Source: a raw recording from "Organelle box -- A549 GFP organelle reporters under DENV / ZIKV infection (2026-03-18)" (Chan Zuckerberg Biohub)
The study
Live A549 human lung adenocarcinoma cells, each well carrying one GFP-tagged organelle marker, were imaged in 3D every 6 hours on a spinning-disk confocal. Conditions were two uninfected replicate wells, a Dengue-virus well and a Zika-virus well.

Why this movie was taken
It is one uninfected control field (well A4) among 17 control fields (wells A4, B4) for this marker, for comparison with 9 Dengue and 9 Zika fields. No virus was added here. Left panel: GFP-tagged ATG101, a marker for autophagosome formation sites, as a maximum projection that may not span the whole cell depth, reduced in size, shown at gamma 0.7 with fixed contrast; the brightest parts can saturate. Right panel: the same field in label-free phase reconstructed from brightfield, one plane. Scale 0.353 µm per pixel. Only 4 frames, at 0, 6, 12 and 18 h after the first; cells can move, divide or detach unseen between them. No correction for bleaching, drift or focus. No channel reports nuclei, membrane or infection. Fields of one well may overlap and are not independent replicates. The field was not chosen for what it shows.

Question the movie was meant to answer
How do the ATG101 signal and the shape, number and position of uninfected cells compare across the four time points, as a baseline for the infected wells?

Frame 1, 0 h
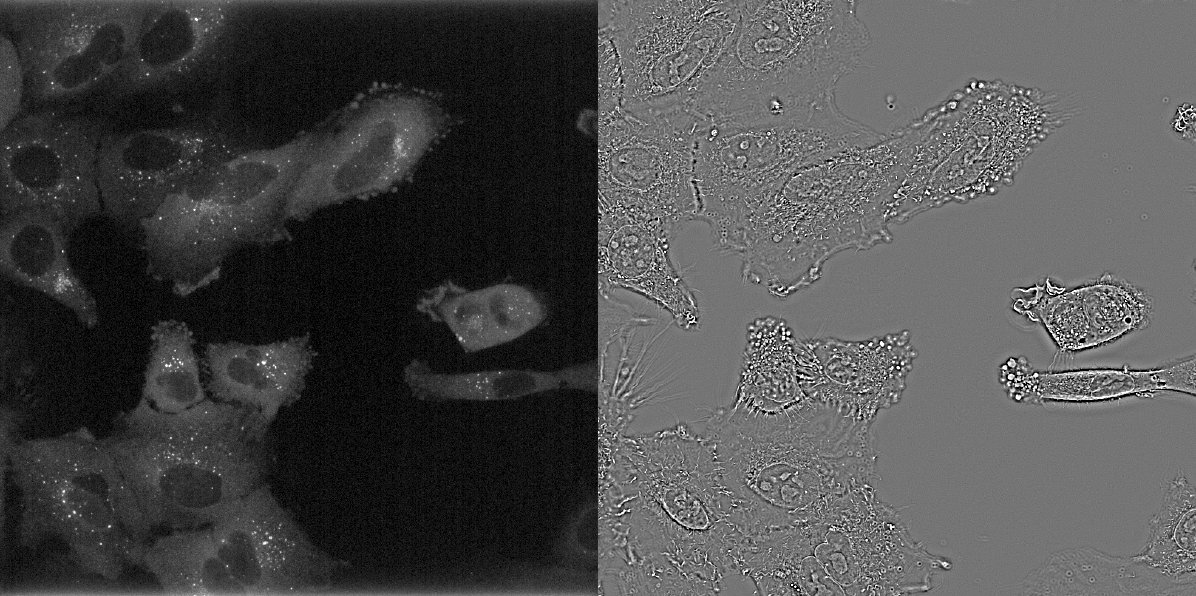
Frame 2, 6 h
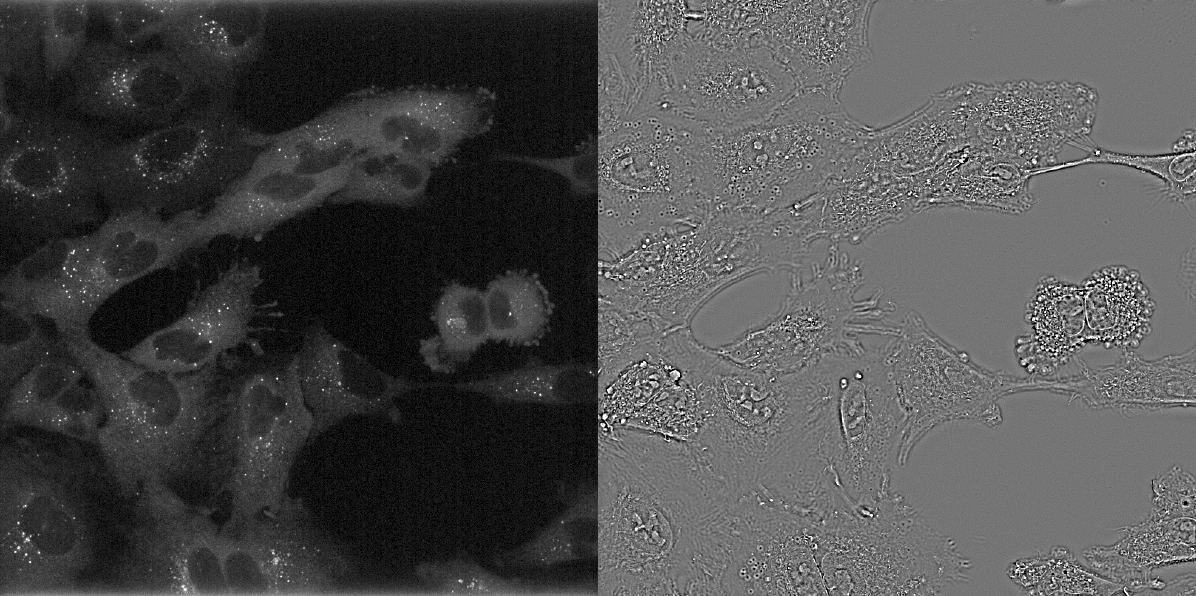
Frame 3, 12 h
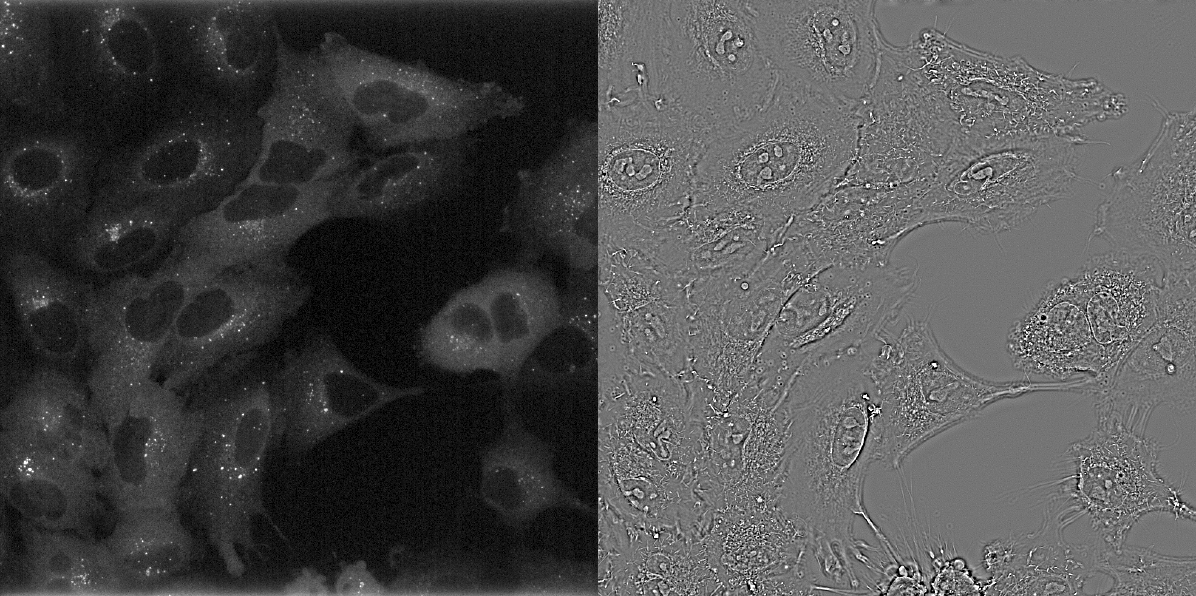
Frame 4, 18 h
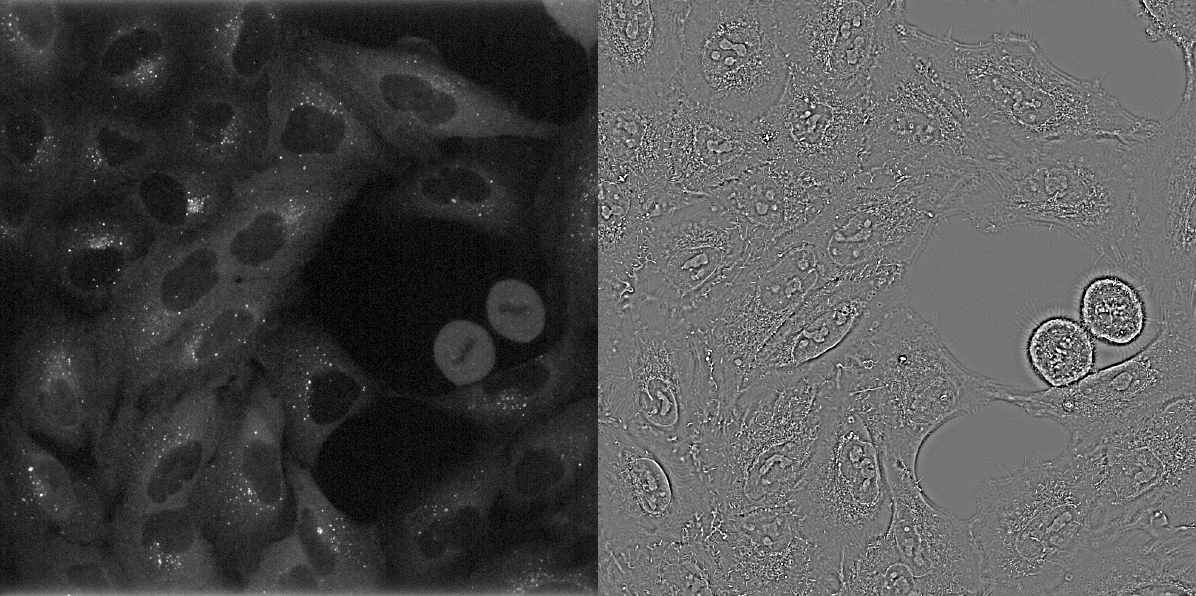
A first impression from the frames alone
Two probable sister cells reach metaphase together at least 18 h after their nuclei became separate. At 18 h both cells are round and each has a dark central bar where chromosomes exclude ATG101. A compact body with two nuclei held the same place at 0, 6 and 12 h. If these are the same cells, at least 18 h separates two nuclei from two metaphase plates. Metaphase usually lasts only tens of minutes, so the mismatch in timing is small compared with the interval. Inherited cell-cycle state is the simplest explanation. A shared local cue or chance remains possible, and identity rests on position across 6 h gaps.

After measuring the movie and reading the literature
Neighbouring cell pair caught dividing at once
In one of six fields checked, two touching lung cancer cells that probably had stayed side by side for at least 12 hours are both caught at the same brief stage of division, which fits the well-known similarity in timing between sister cells, but it is a single case and nobody saw them born as sisters.

The deciding tests could not be run: the pair's birth is not on film, and frames are 6 h apart. The one comparison available, repetition, came out against a general claim. A touching metaphase pair appears in 1 of 6 fields (0 of 5 other movies), and a neighbouring pair in another control field is out of step.

The observation itself holds. At 18 h two touching, rounded A549 cells each carry a narrow central bar that excludes GFP, and single-plane phase shows a chromosome band in each, so the GFP projection alone did not make them. The bars measure 10.6 x 3.2 and 11.5 x 3.1 µm in cells of 347 and 370 µm². They are about 60 degrees apart and each is central in its own cell: two metaphases (or late prometaphases), not one anaphase, which looks quite different in another field.

A compact two-nucleus body occupies the same spot at 0, 6 and 12 h, within about 3 µm of the pair's later mean position. Phase shows a line between the nuclei at 0 h and a cleft at 6 h. With two separate plates later, a binucleate cell is unlikely, although the GFP border is weak at 0 and 12 h. Identity is a strong inference from position and isolation. Integrated GFP falls about a third at rounding, so it does not prove it. Sisterhood is inferred. The '18 h since the nuclei became separate' is a lower bound that depends on identity.

Inherited cell-cycle state is untested. It is the leading explanation because published sisters differ by only a few hours: r = 0.85 and 2.3 ± 2.7 h in leukaemia cells, r = 0.73 in a colon cancer line. With assumed values in that range, both sisters would be in metaphase together in 7-20% of cases when one is, against 1-3% for unrelated cells: modest support, about 5-fold, for a case picked because it was striking. Chance is a live rival, since roughly 8-10 mitotic figures were inspected. So is local timing: uninfected2_8 holds four rounded or mitotic cells at 18 h, although the main field shows no other plate.

Staging was by eye; my threshold also flagged interphase nuclei.

The record has no paper and does not mention this. The nearest opened result, PMC6303304, measured 85 sister pairs. Sister correlations have been reported since at least the 1950s, and lineage similarity in A549 under toxin. Nothing is left as new beyond one example; scoring every field for concordant and discordant apposed pairs would be the useful next step.

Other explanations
Chance among neighbours, about 20%. For: roughly 8-10 mitotic figures in 24 frames were inspected, and with one to three neighbours each at about 1-3% per unrelated neighbour one coincident pair somewhere is not very rare; the pair was selected after the fact. Against: this pair is isolated, with essentially one partner.
Local cue or partial culture synchrony, about 11%. For: four rounded or mitotic cells at 18 h in uninfected2_8, with none noted there earlier. Against: no other plate in the main field at 18 h, and the uninfected2_8 cells are at different stages. It may also act together with kinship.
Replacement by other cells between 12 and 18 h, about 3%. For: the 6 h gap and the GFP fall of about a third. Against: same place, similar brightness, no vacated pair elsewhere.
Binucleate single cell, about 1%. For: the weak GFP border at 0 and 12 h. Against: the phase line and cleft, and two separate round cells each with its own plate; a binucleate cell would normally pool its chromosomes in one mitosis (established knowledge).
One cell in late anaphase or telophase, below 1%. Against: the bars are not parallel, and each is central in a full-sized round cell about 23 µm apart; real anaphase in uninfected2_8 shows two bars in one elongated body.

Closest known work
Nearest: PMC6303304 (opened, passages): leukaemia cells in micro-trenches; cycle 19.7 ± 2.6 h, sister differences 2.3 ± 2.7 h in 85 pairs, r = 0.85 against 0.25 for random pairs. Same phenomenon, measured properly; differs in cell type and dense sampling. What is left as new here: nothing beyond one example in ATG101-reporter A549 cells.
PMC6299096 (opened, passages): colon cancer line; sister inter-mitotic times r = 0.73 in 80 pairs, and unrelated cells at similar distance do not share fate to the same degree. Same explanation; different line.
PMC13473582 (opened, passages): bone marrow stromal colonies; defines sister 'desync' and states that positive sister correlations have been reported since at least the 1950s. Same idea; different cells.
PMC6039982 (opened, passages): A549 pedigrees; sister sub-trees look alike and trees tend to be symmetric. Same cell line, but under yessotoxin and without a plate-level timing test.
PMC10686135 (opened, passages): A549 tracking; related numbers of descendants of sisters. Same line, toxin-exposed.
PMC13624361 (abstract only): synchronisation in MDA-MB-468 lineages.
PMC12271079 (abstract only): model in which inherited transcription rates explain lineage correlations in cycle duration.

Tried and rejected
Automated detection of rounded cells from phase-edge energy gave 362 hits, mostly debris and texture; abandoned for eye scoring, which was unblinded and by one reader.
The plate threshold also flags interphase nuclei and fragments several other mitoses, so it was not used as a classifier.
Automatic nuclear areas merged or fragmented nuclei, so no claim is made about nuclear growth.
The round touching pair at 18 h in uninfected1_4 looked like a repeat, but the cells are smaller, contain GFP puncta and dark nuclear areas, and lack plates; probably just-divided or rounded cells, not a metaphase pair.
The discordant pair in uninfected2_8 also rests on position and appearance across 6 h, and its kinship is unknown.
The integrated-GFP match was not used as proof of identity: the projection may miss depth, and the value falls about a third at rounding.
Not done: systematic scoring of all 17 control fields. Only 4 control fields, including this one, were opened, and all 40 calls are used, so no further test could be run at revision.

